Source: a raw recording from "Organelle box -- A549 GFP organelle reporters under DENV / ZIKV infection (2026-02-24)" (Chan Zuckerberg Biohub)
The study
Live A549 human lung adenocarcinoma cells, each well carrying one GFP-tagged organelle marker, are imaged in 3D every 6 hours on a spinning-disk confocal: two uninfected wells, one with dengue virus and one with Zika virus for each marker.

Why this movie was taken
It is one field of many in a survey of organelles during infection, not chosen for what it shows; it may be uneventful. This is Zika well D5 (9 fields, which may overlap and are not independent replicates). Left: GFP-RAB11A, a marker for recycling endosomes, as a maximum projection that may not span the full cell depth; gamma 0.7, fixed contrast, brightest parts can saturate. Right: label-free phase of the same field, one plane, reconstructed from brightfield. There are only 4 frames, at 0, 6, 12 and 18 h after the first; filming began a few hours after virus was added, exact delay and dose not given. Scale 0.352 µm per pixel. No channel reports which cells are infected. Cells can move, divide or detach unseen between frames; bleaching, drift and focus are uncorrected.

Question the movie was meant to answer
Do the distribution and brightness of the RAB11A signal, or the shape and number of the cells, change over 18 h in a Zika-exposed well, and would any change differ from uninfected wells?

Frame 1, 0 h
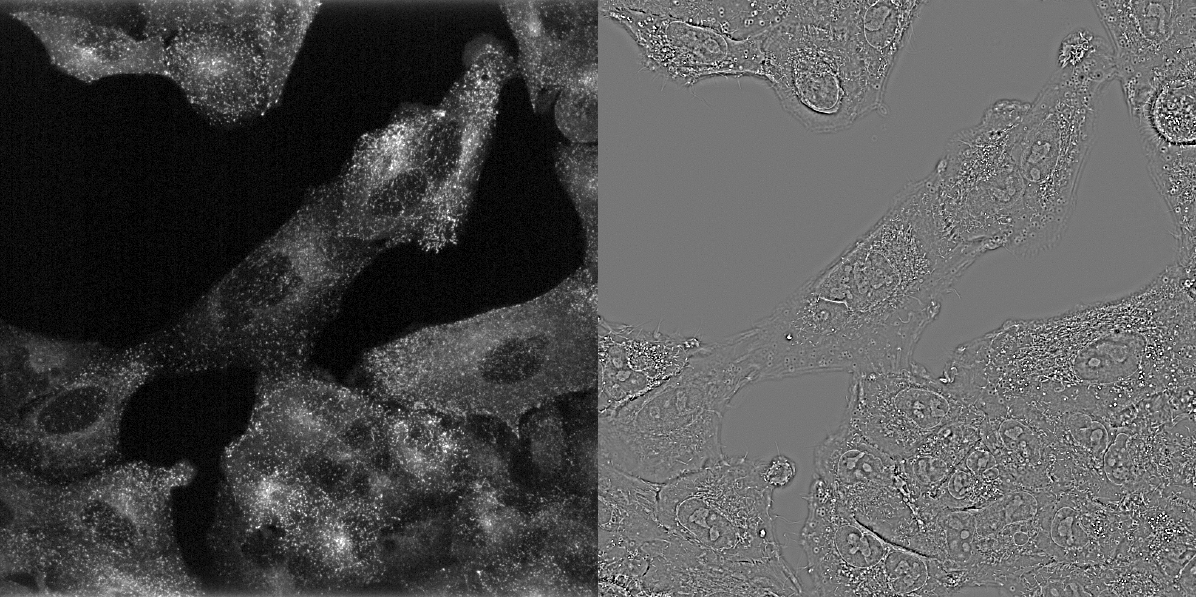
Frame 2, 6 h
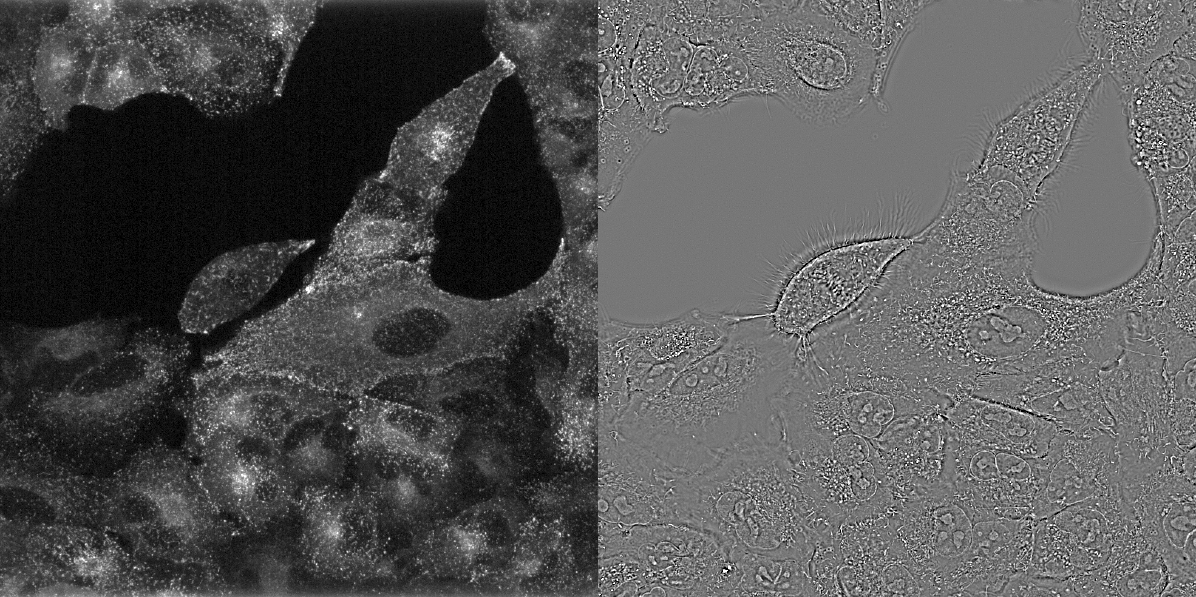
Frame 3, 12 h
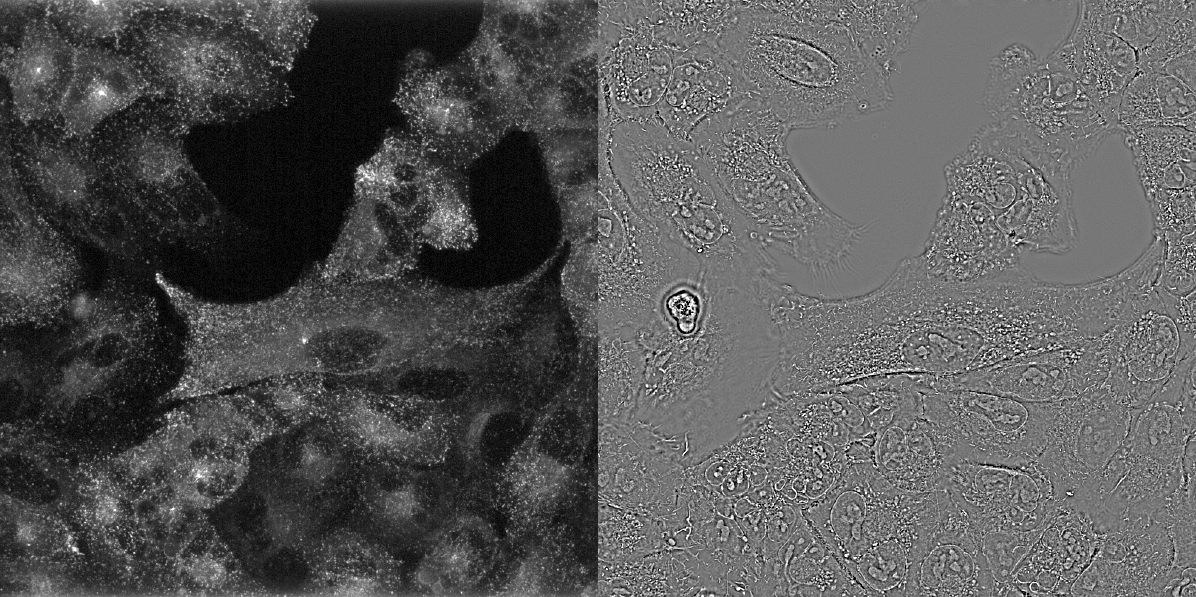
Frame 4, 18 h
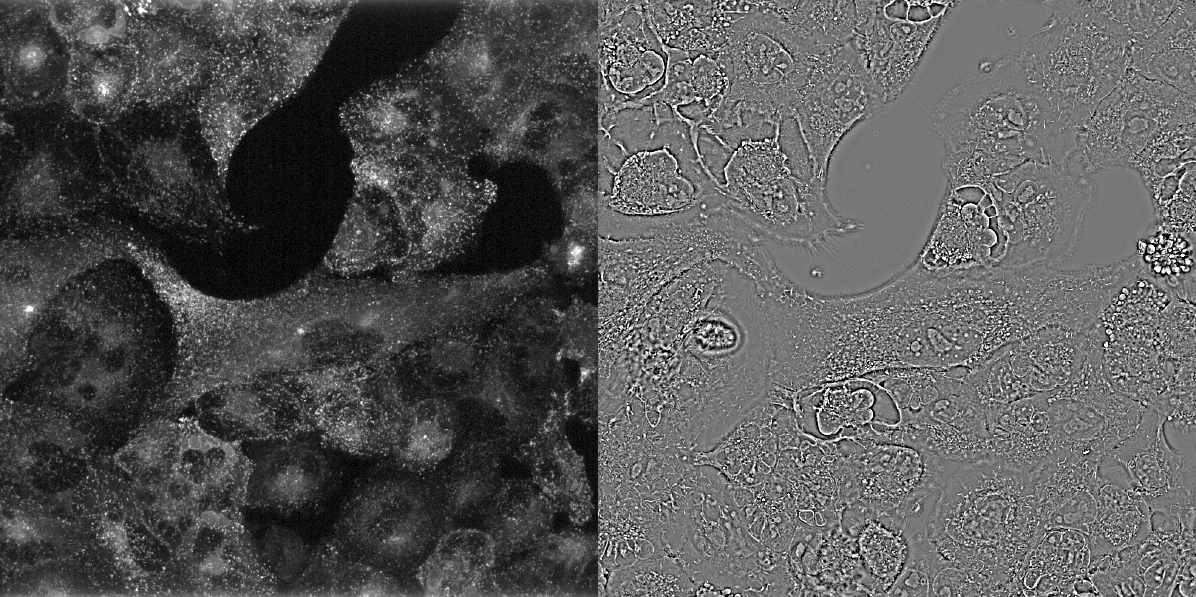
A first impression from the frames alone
Cytoplasm reorganises strongly while the juxtanuclear RAB11A store stays in place. Between 12 and 18 h the phase view of these neighbouring cells changes from ordinary granular spread cells to compact, sharp-edged masses among clear areas. In the matching region RAB11A still forms bright star-like juxtanuclear clusters, much as at 12 h. If these are the same cells, the centrosomal recycling store outlasts a large loss or displacement of organelle-rich cytoplasm. That would make the change selective (swelling of another compartment, or organelles collapsing toward the nucleus) rather than general breakdown. Infection is a plausible cause but is not shown.

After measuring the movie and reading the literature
Zika-well cells form clear compartments; recycling hub stays
Between 12 and 18 hours some cells in one Zika-exposed well develop clear, sharp-edged compartments that crowd their granular contents, resembling the cell swelling already known for Zika, while in two of four cells followed a bright cluster of recycling endosomes beside the nucleus was still there.

Between 12 and 18 h some cells in this Zika-exposed field change form. In the upper-left sheet, spread granular cells become sharp-edged masses among clear, ridge-bordered areas. Three cells elsewhere show it better: closed clear compartments, absent 6 h earlier, beside a crowded granular mass. On shuffled tiles scored with the key closed, the strict form was in 7 of 27 Zika tiles, five of them in this field, and 0 of 27 dengue or uninfected tiles. I had seen the fields before, one cell may fall in two tiles, and every Zika field is from one well. The automatic ridge measure rose fourfold here, but at 18 h an uninfected field scored as high as the weakest Zika field.

What could not be tested comes first for any cause: no marker shows infection, none shows the ER, and there is no second Zika well. The two lower upper-left cells may have contracted rather than swollen.

The recycling endosomes do stay in part. Two of four cells paired by eye keep a bright juxtanuclear cluster (0.417 to 0.461 and 0.578 to 0.607). The two with the most obvious compaction had only dim, diffuse signal at both times and lost 12% and 28%. In cell A the surround fell in all eight directions, in B it did not. Equal falls occurred in only one matched cluster in each of the other two Zika fields and in none of 15 elsewhere, too few to decide. Persistence itself is ordinary: clusters are about as stable in uninfected fields.

Clear regions are not uniformly empty of RAB11A. Signal fell by about 60% in both parts of cell F and one of E while their masses held steady; another part of E was already dark, and G did not fall. A maximum projection adds signal from above and below a compartment and may fill it in; it can also make a cluster from another depth seem to belong to the compacted mass. Phase is one plane, so gaps between cells can resemble compartments. Neighbours in the same plane are unchanged, so focus alone is unlikely.

The nearest paper opened reports paraptosis-like vacuolation in Zika-infected myoblasts, with similar results in neural progenitors and an ER origin given in review. A549 cells round from about 24 h after infection. The record has no paper. Swelling like that known for Zika is the best explanation, at about 0.7 for the clearest cells. What remains new is small: a RAB11A view of such cells, resting on two cells. Imaging ER and viral markers in the same cells, in a second well, would settle it.

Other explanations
1. Body contraction or organelle collapse over thin lamella. FOR: C and D had smooth lamellae and low RAB11A surround at 12 h. AGAINST: closed, septate compartments in E, F, G. About 0.4 for C and D, 0.1 for E-G.
2. Well-position, density or general death effect, not virus. FOR: one Zika well; dead or blebbing cells at 18 h; untested. AGAINST: 0 of 27 non-Zika tiles. About 0.2.
3. ER concentrated into perinuclear viral compartments as the mass itself. AGAINST: the mass contains nucleus and most granules. About 0.05, and it would not explain the clear space.
4. Gaps between cells rather than compartments inside them. FOR: the ridged areas of C and D border several cells, and phase is one plane. AGAINST: E and F compartments lie inside one outline (by eye). About 0.25 for parts of the C/D area, 0.1 for E-G.
5. Focus or reconstruction artefact. AGAINST: unchanged neighbours in the same plane. About 0.03.
6. Clusters lie in overlying unchanged cells. A coarse mask comparison puts GFP and phase within 0-6 px of each other at all frames, 0 px at 18 h (correlation 0.63-0.84), so panel misalignment is not the cause, but depth cannot be resolved in a projection. About 0.1 for A and B.
These overlap and are not meant to sum to one.

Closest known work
Nearest opened: PMC7508361, Zika vacuolation, paraptosis-like, in human myoblasts at 48 h. Same: large vacuoles after Zika. Differs: cell type, fixed samples; passages read do not follow RAB11A.
PMC9555206 (opened): 217 of 247 infected neural progenitors vacuole-positive. Other cells; no RAB11A in passages read.
PMC6971992 (opened; review): ER-derived vacuoles by time-lapse and electron microscopy.
PMC9431523 (opened): A549 impedance falls from about 24 h with rounding; same cell line, vacuoles not found in passages read.
PMC10754076 (opened): ER concentrated near the nucleus; different structure.
PMC6500006 (opened): Zika envelope protein with Rab11 at 15 min; entry only.
PMC5470047 (Monel 2017; not openable): known here only through the papers above.
PMC9124743 (not opened; abstract): Rab11 and a coronavirus.
Left as new: only the RAB11A view of such cells in A549, which rests on 2 of 4 cells and was not found in 10 searches.

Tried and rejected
First vacuole detector missed vacuoles visible by eye, so its near-zero counts are not used. Ridge length finds them but also rounded, granular and dead cells. Bright-cluster counts per field show no loss at 18 h in any field: against a disrupted recycling store, but also no sign of a special Zika response. Whole-field cross-correlation gave inconsistent shifts; replaced by a coarse mask comparison. I dropped my earlier claims that clear interiors are uniformly RAB11A-poor (G and E right go against) and that puncta line the vacuole rim (seen by eye in one cell, not measured). A folder 'other10' present in the data directory was not among the five movies I opened and was not read.

